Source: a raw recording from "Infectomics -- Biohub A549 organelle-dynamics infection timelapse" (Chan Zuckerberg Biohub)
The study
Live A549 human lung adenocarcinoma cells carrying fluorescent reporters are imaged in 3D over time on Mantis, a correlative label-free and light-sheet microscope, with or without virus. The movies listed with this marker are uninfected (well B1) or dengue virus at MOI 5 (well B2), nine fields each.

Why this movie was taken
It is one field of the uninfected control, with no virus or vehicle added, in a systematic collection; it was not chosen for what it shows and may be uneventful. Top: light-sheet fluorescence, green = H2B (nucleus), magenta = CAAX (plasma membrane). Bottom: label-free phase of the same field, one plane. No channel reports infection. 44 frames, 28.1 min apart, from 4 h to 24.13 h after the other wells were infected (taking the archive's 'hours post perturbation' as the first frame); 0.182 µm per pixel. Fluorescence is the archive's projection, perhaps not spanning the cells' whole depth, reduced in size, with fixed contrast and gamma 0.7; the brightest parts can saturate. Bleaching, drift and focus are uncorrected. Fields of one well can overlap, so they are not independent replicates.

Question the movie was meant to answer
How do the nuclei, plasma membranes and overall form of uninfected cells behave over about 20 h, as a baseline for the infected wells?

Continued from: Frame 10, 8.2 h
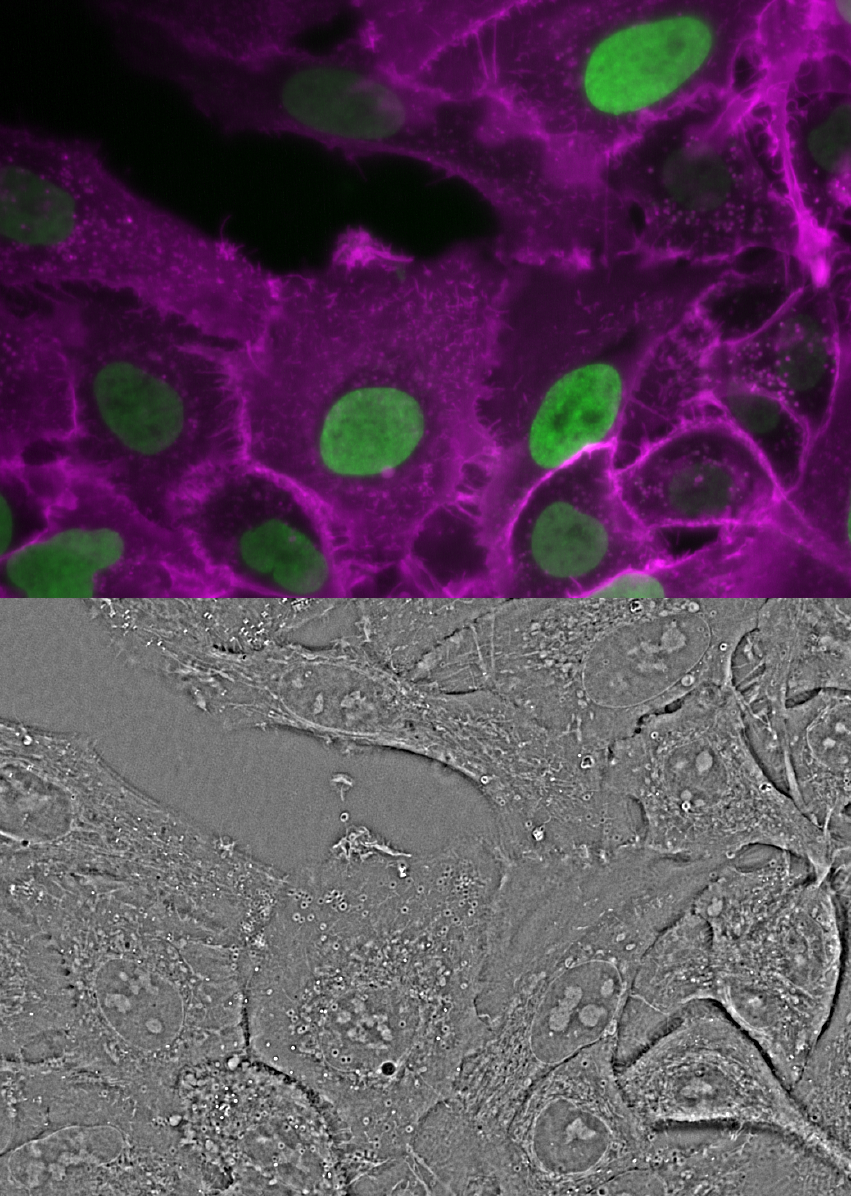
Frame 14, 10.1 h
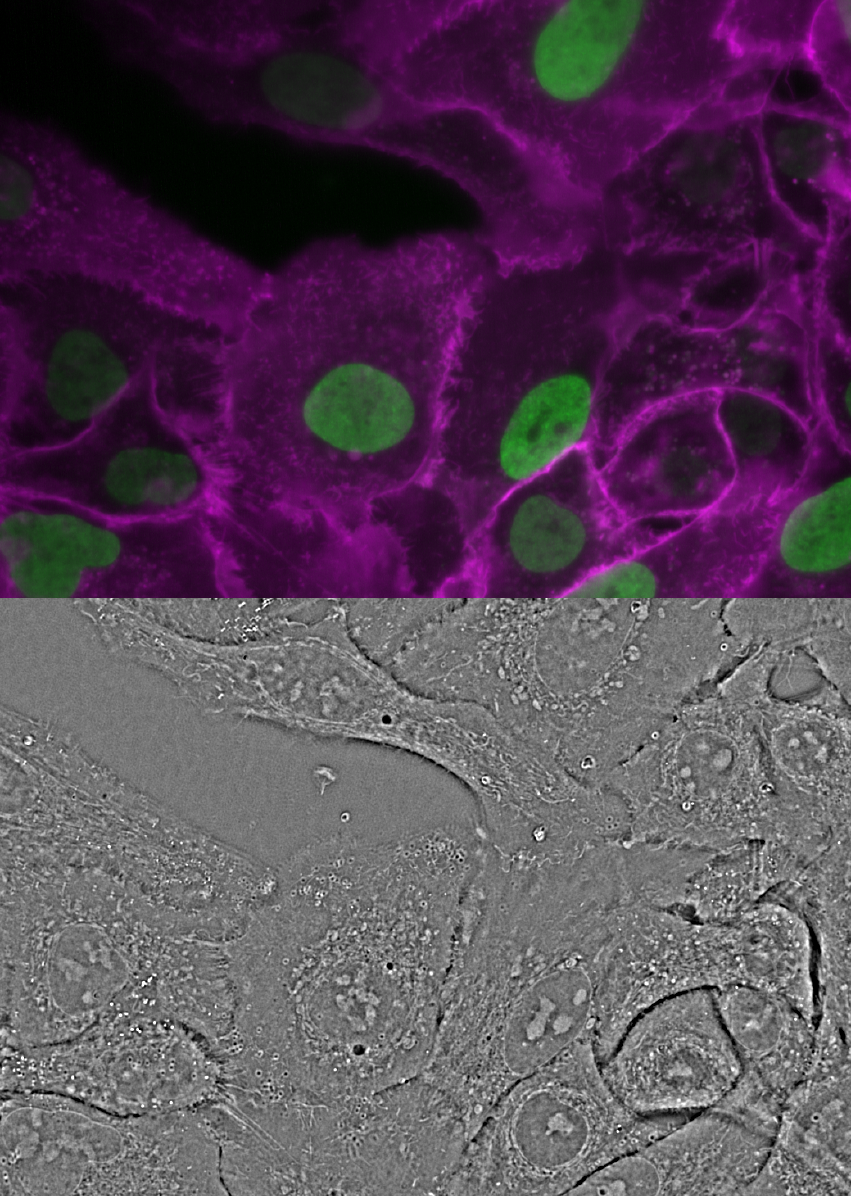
The cell whose thick, CAAX-rich border and nucleus earlier moved into the closed bare patch is apparently now migrating as a whole. It squeezes between its neighbours, carrying its nucleus roughly 25 µm, or about 0.2 µm/min. Fibres trail from its rear in both views, probably retraction fibres. Its nucleus keeps pace, unlike the crawling cell's. The neighbour's nucleus ahead becomes briefly indented and shifts aside, suggesting compression, while the vacated site remains cell-covered.

Among the small cells, the thick CAAX strand collapses by 8.7 h, and a slit of bare substrate opens where it ran. The slit reaches about 4 µm wide at 9.1 h and is sealed again by 10.1 h, so this contact can tear and heal within about 90 min. The punctate cell then loses its tail and angular shape, the dark opening beneath it shrinks, and it forms a clean border with one of the paired cells. This supports the strand as a tension-bearing anchor, since released.

The central cell's ruffle is largely flattened by 8.7 h and gone by 9.1 h, leaving the edge only 2–3 µm farther into the gap. The brightest nucleus travels a further 8 µm or so, more slowly than before, while its rotation nearly stops. No mitosis or death is visible.

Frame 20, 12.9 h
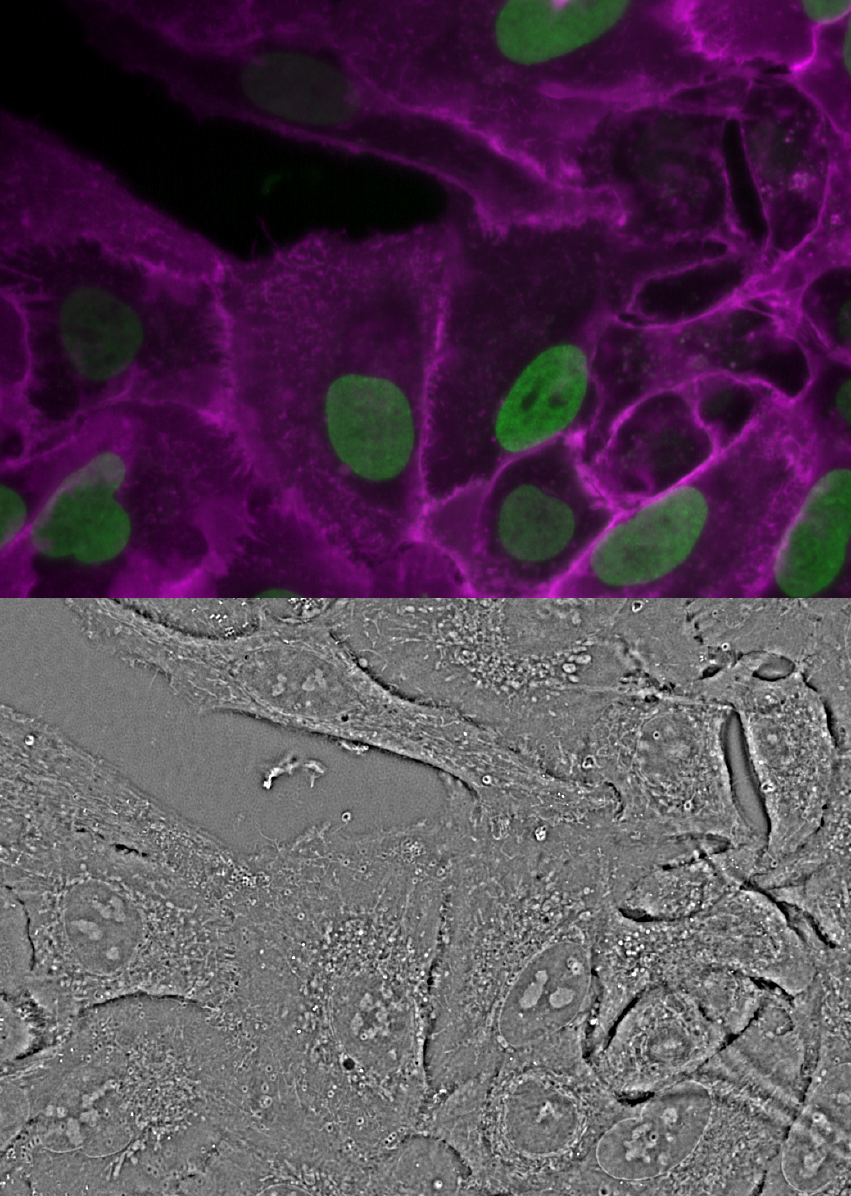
The small cells tear the healed contact open again, then partly re-close it. The slit of bare substrate reappears between the same two cells by 10.6 h, gapes to roughly 8 µm by 11.5 h, and narrows to about 4–5 µm by 12.9 h. CAAX-rich strands converge at its lower end, suggesting that contractile pulling outmatched weak adhesion before the cells respread.

Meanwhile a large neighbour brings its nucleus up beside the punctate cell, mostly by 12.0 h. Its border straightens while the punctate cell and its partner become smaller and flattened, as expected if it crowds or overlaps them. Phase still shows the punctate cell's nucleus, so its faded H2B is no sign of loss.

The migrating cell leaves the field almost entirely, and the neighbour with the lobed nucleus spreads into its space. At the large gap, the border between the central and crawling cells mainly straightens, giving ground by a few micrometres beside the gap and gaining about as little lower down. The central cell's nucleus rotates by about 60° and shifts some 7 µm, now the clearest nuclear rotation in view. The crawling cell's nucleus reverses, moving some 4 µm back toward the gap with little rotation. No mitosis or death is visible.

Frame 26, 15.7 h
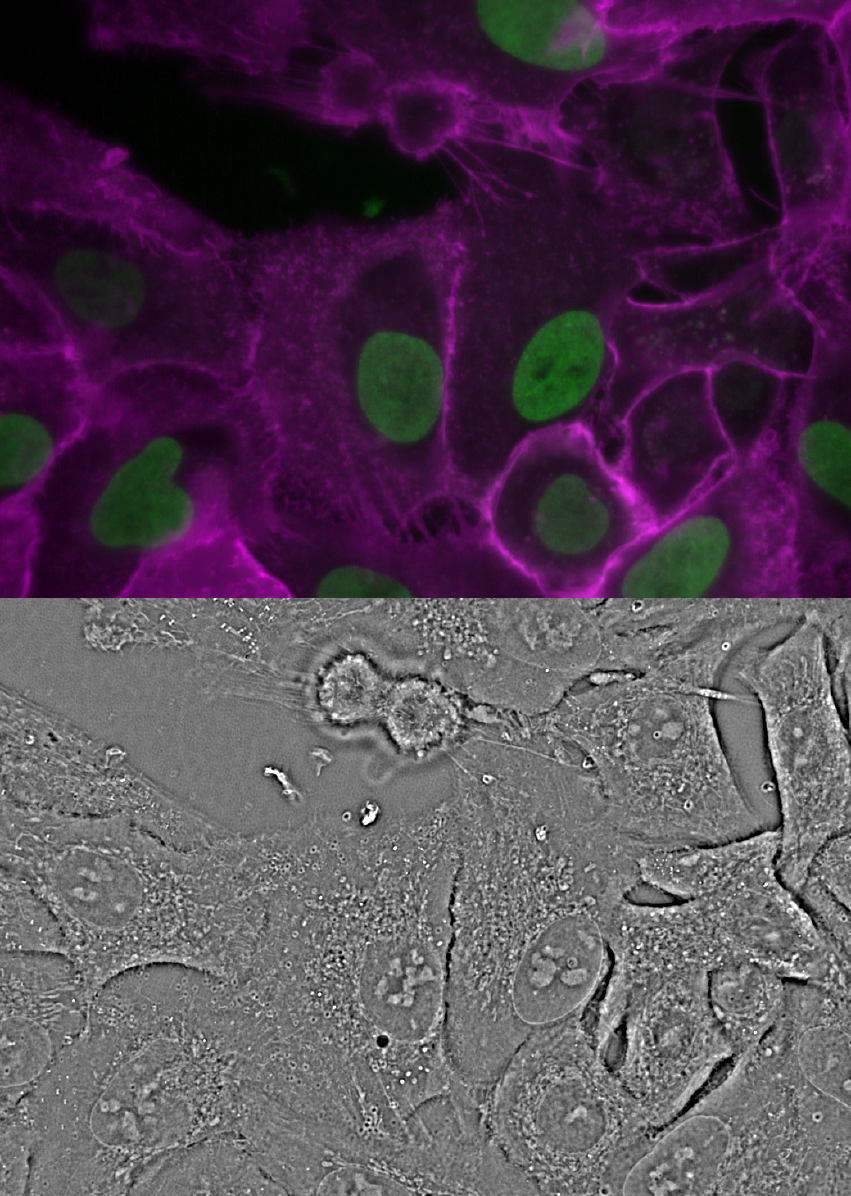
The sheet has its first visible division: the elongated cell bordering the large gap enters mitosis and splits. It is still flat at 14.8 h with a smooth, oval nucleus. By 15.2 h it has drawn into a thick spindle shape, its H2B an irregular, compact patch that is probably condensed chromosomes. At 15.7 h it is two similar rounded bodies, each about 10–11 µm across, pressed together, as expected of late cytokinesis. Cortical actomyosin tension and loosened adhesions probably drive the rounding, while the CAAX-rich retraction fibres left behind may guide respreading. H2B is not clear in the daughters, probably because the dim chromatin lies outside the projected depth, so equal segregation is unproven.

Among the small cells, the slit widens again to about 7–8 µm, so its partial closure was temporary. The small neighbour beside the crawling cell's nucleus withdraws its pointed flap and becomes rounder in outline but keeps its interphase nucleus; fibres then span its junction with the central cell.

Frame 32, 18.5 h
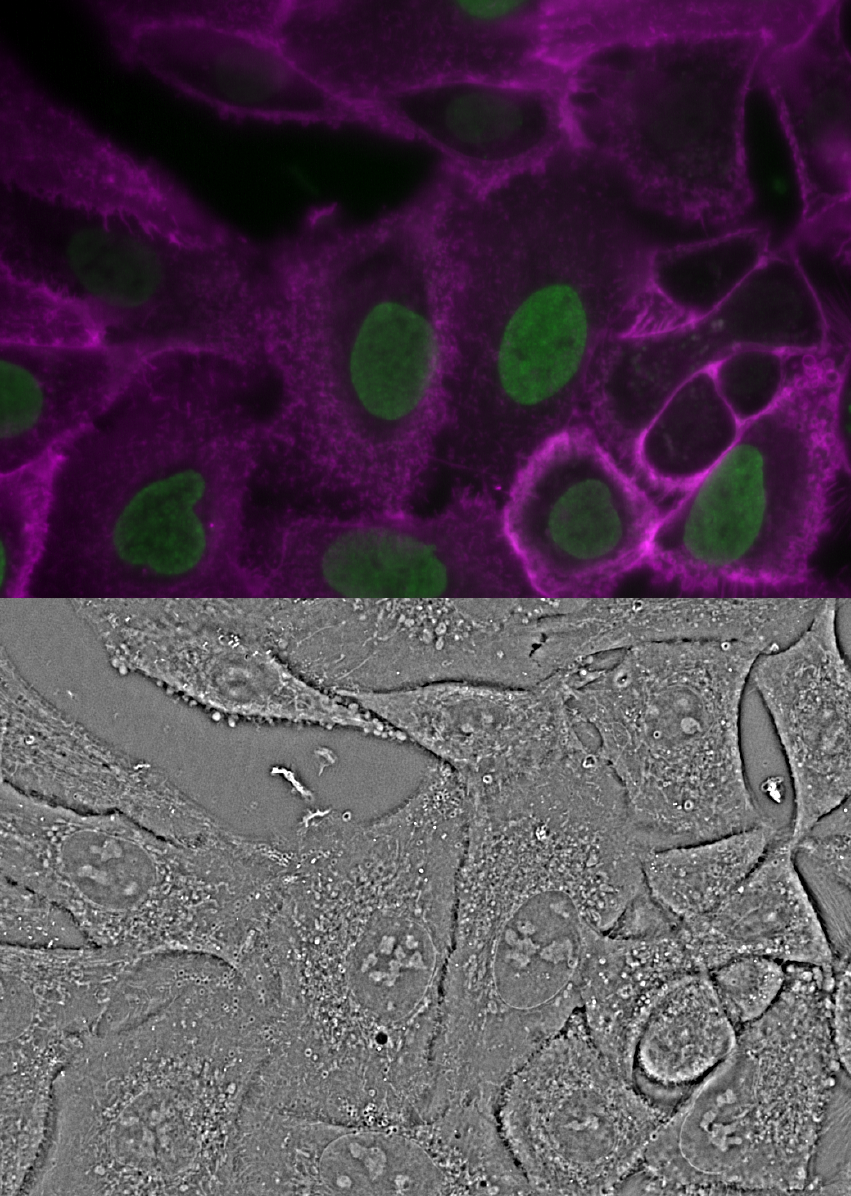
The division finishes, and both daughters reattach and spread. They go from round to tapered, roughly doubling in length by 16.2 h, then flatten more slowly along the large gap. Each now shows a dim interphase-like nucleus in H2B, with nucleoli in phase. Both therefore inherited chromatin and rebuilt nuclei, though exactly equal segregation is still untested. Respreading probably reflects relaxing mitotic cortical tension plus renewed integrin adhesion and actin protrusion; the fine projections on the outer daughter's gap-facing edge fit that.

Among the small cells, one angular cell becomes a smooth, thick-edged oval of about 14 × 16 µm, mostly between 17.6 and 18.5 h. The large neighbour's nucleus has moved roughly 11 µm up against it, so crowding may be responsible. Mitotic entry is possible too, but no condensed chromosomes are visible. The slit first lengthens to about 45 µm, joining a second opening at its far end by 17.6 h, then re-closes from that end to about 24 µm by 18.5 h, so the contact is still tearing and sealing. The paler central-cell border in CAAX probably reflects imaging depth, since phase still shows it.

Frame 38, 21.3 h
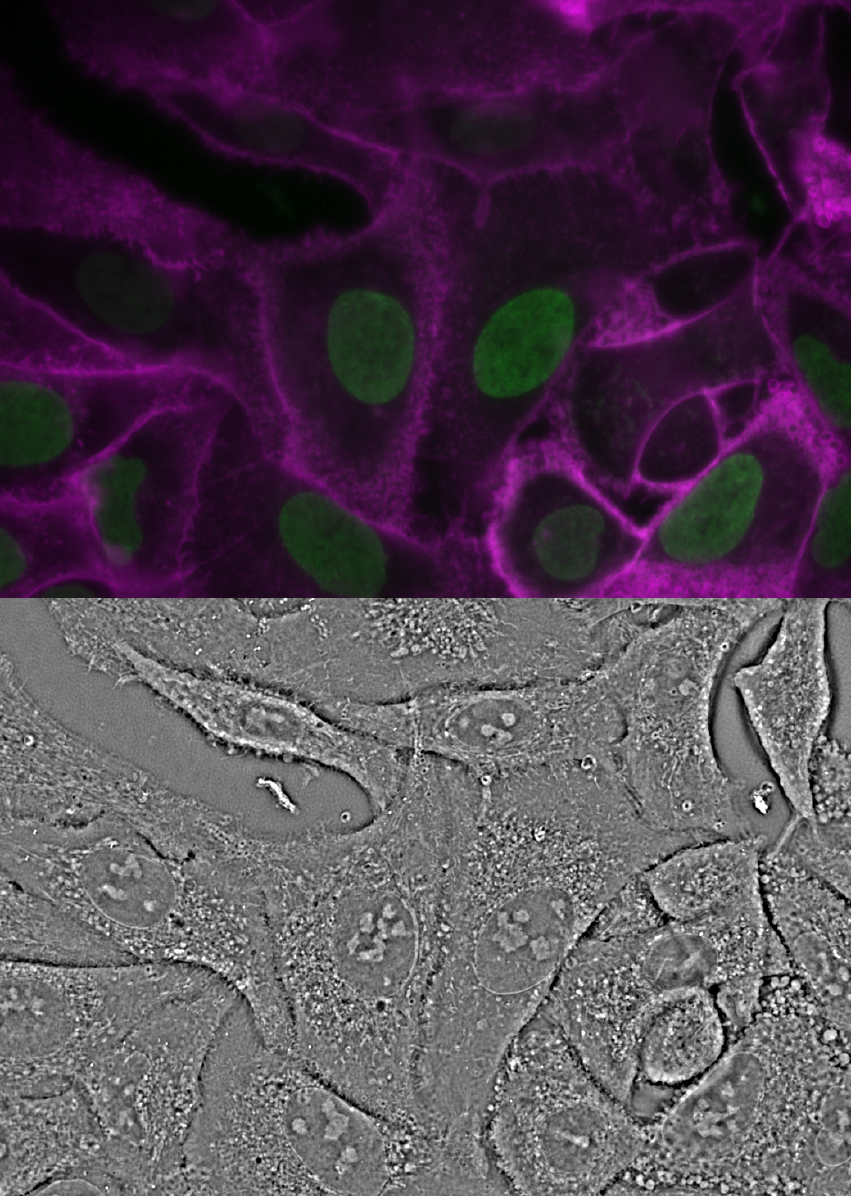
The sheet has its second visible division, in the neighbour with the lobed nucleus, and this time H2B shows the chromosomes. Flat at 18.5 h, the cell is round by 19.0 h with a metaphase plate, and CAAX-rich retraction fibres radiate over the ground it vacated. By 19.4 h two round daughters lie on either side of the plate, so the spindle, probably steered by cortical cues, set the division direction. The daughter fully in view has flattened by 19.9 h, and its re-formed nucleus becomes bent and indented, perhaps through pressure or incomplete rounding out. The nuclei of the neighbours on two sides shift several micrometres toward the vacated area.

From 19.9 h the large gap's inner end closes by roughly 5–6 µm as an earlier-born daughter stretches around it, showing it is motile again.

The oval small cell shrinks slightly without dividing, which favours crowding over mitotic entry; a pocket opens at its lower corner. The slit reopens along its upper part by 19.5 h and is widest at 20.4–20.9 h. By 21.3 h the cell on its far side has drawn into a sharp corner that projects into the slit, so the opening shrinks again by about a third.

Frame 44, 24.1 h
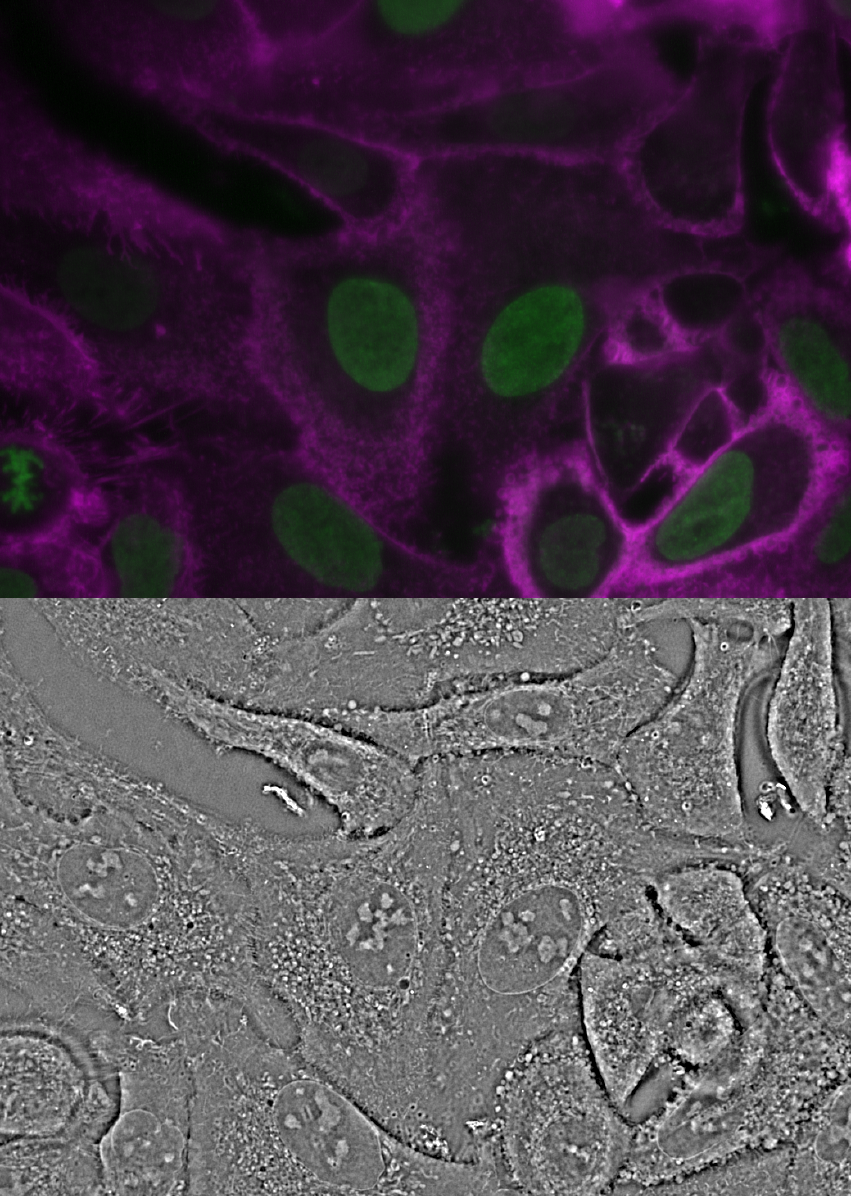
The sheet ends with its third visible mitosis, in the cell beside the second division's daughter. Flat with an interphase nucleus at 23.7 h, it is round by 24.1 h. Its H2B is condensed into an irregular chromosome mass, suggesting prometaphase, and CAAX-rich retraction fibres mark its former spread. The bent daughter nucleus fills out into a smooth oval by about 23.2 h, so that deformation was reversible.

The gap's inner daughter steadily shifts its nucleus about 12 µm around the end, broadening there as the gap recedes several micrometres. The cell beside the slit narrows and shifts toward it, roughly halving its width but opening bare substrate behind.

Among the small cells, the oval one becomes angular and its pocket enlarges, probably through contraction. From 22.7 h its CAAX-rich neighbour gains membrane-rimmed dark spaces, perhaps vacuoles or folds. Such shapes arise without virus. No death is visible.

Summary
A549 cells form a loosely joined sheet in which actin-driven protrusion, probable actomyosin contraction and weak adhesion keep redrawing the borders. At 4 h every clearly visible nucleus is in interphase and two bare areas lie open. A crawling cell spreads a lamella into the larger gap at 4.9 h, pauses, then trades edge with the central cell, after which their border shifts by only a few micrometres. The small patch closes by 7.3 h, and the cell that filled it later migrates away. Meanwhile the small cells compact, loosen and pull apart. A slit between two of them opens by 8.7 h, seals by 10.1 h, tears again by 10.6 h and then widens and narrows without closing.

Three mitoses come late. One cell rounds at 15.2 h and is in late cytokinesis at 15.7 h. A second shows a metaphase plate at 19.0 h and two daughters at 19.4 h. A third is still condensed at 24.1 h. The daughters followed in view respread within hours, and one helps shorten the large gap after 19.9 h. No death is visible.

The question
The movie answers partly. Interphase nuclei stay mostly smooth and oval while rotating and shifting (4.0, 5.4, 8.2 h). Indentation is mostly brief or reversible, although one nucleus stayed lobed for about 10 h before its cell divided. Membranes ruffle, retract and exchange borders, and contacts tear and partly re-form. The full rounding with CAAX-rich retraction fibres occurs only at mitosis (15.7, 24.1 h), and cells followed through it flatten again; one crowded small cell became a compact oval without dividing (18.5 h). Puncta, angular contraction and dark membrane-rimmed spaces also occur without virus. However, this is one small field, cells enter and leave it, and dim nuclei can lie outside the projection. The whole field also drifts by up to several micrometres between frames, so small uncorrected displacements mislead. H2B and CAAX fade overall, probably through bleaching, so intensity is no baseline, and rates need the other fields.

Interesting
1. The crawling cell's nucleus turned about 130° in one direction from 4.0 to 7.3 h, drifted about 20 µm from its leading edge, then turned back by about 15° once pressed against a neighbour. The central cell's nucleus later turned about 60° (10.1–12.9 h). Dynein or actomyosin forces acting through LINC complexes could drive this; in glioma cells, which of the two moves the nucleus depends on the cell line (PMC3972233). I am confident of the rotation, not the cause. Track nucleoli during dynein or myosin II inhibition, or nesprin/SUN knockdown.

2. Only three mitoses were visible, all from 15.2 h, fewer than daily division would suggest for over a dozen cells. Two other fields of the same well show dividing cells at 4.0–4.9 h and 11.0–12.0 h, so the late timing is probably chance in a small field rather than a well-wide delay. Crowding or light dose could still lower the rate. Count divisions in all nine fields and in unilluminated wells, with a FUCCI cell-cycle reporter.

3. The small, dim-H2B cells contracted and separated repeatedly, and dark membrane-rimmed spaces appeared there from 22.7 h. This may mark a contractile or stressed subpopulation, with vacuoles, folds or intercellular pockets. The shapes are clear, their identity is not. Test with E-cadherin and phospho-myosin staining, fluid-phase dextran, and full 3D stacks.

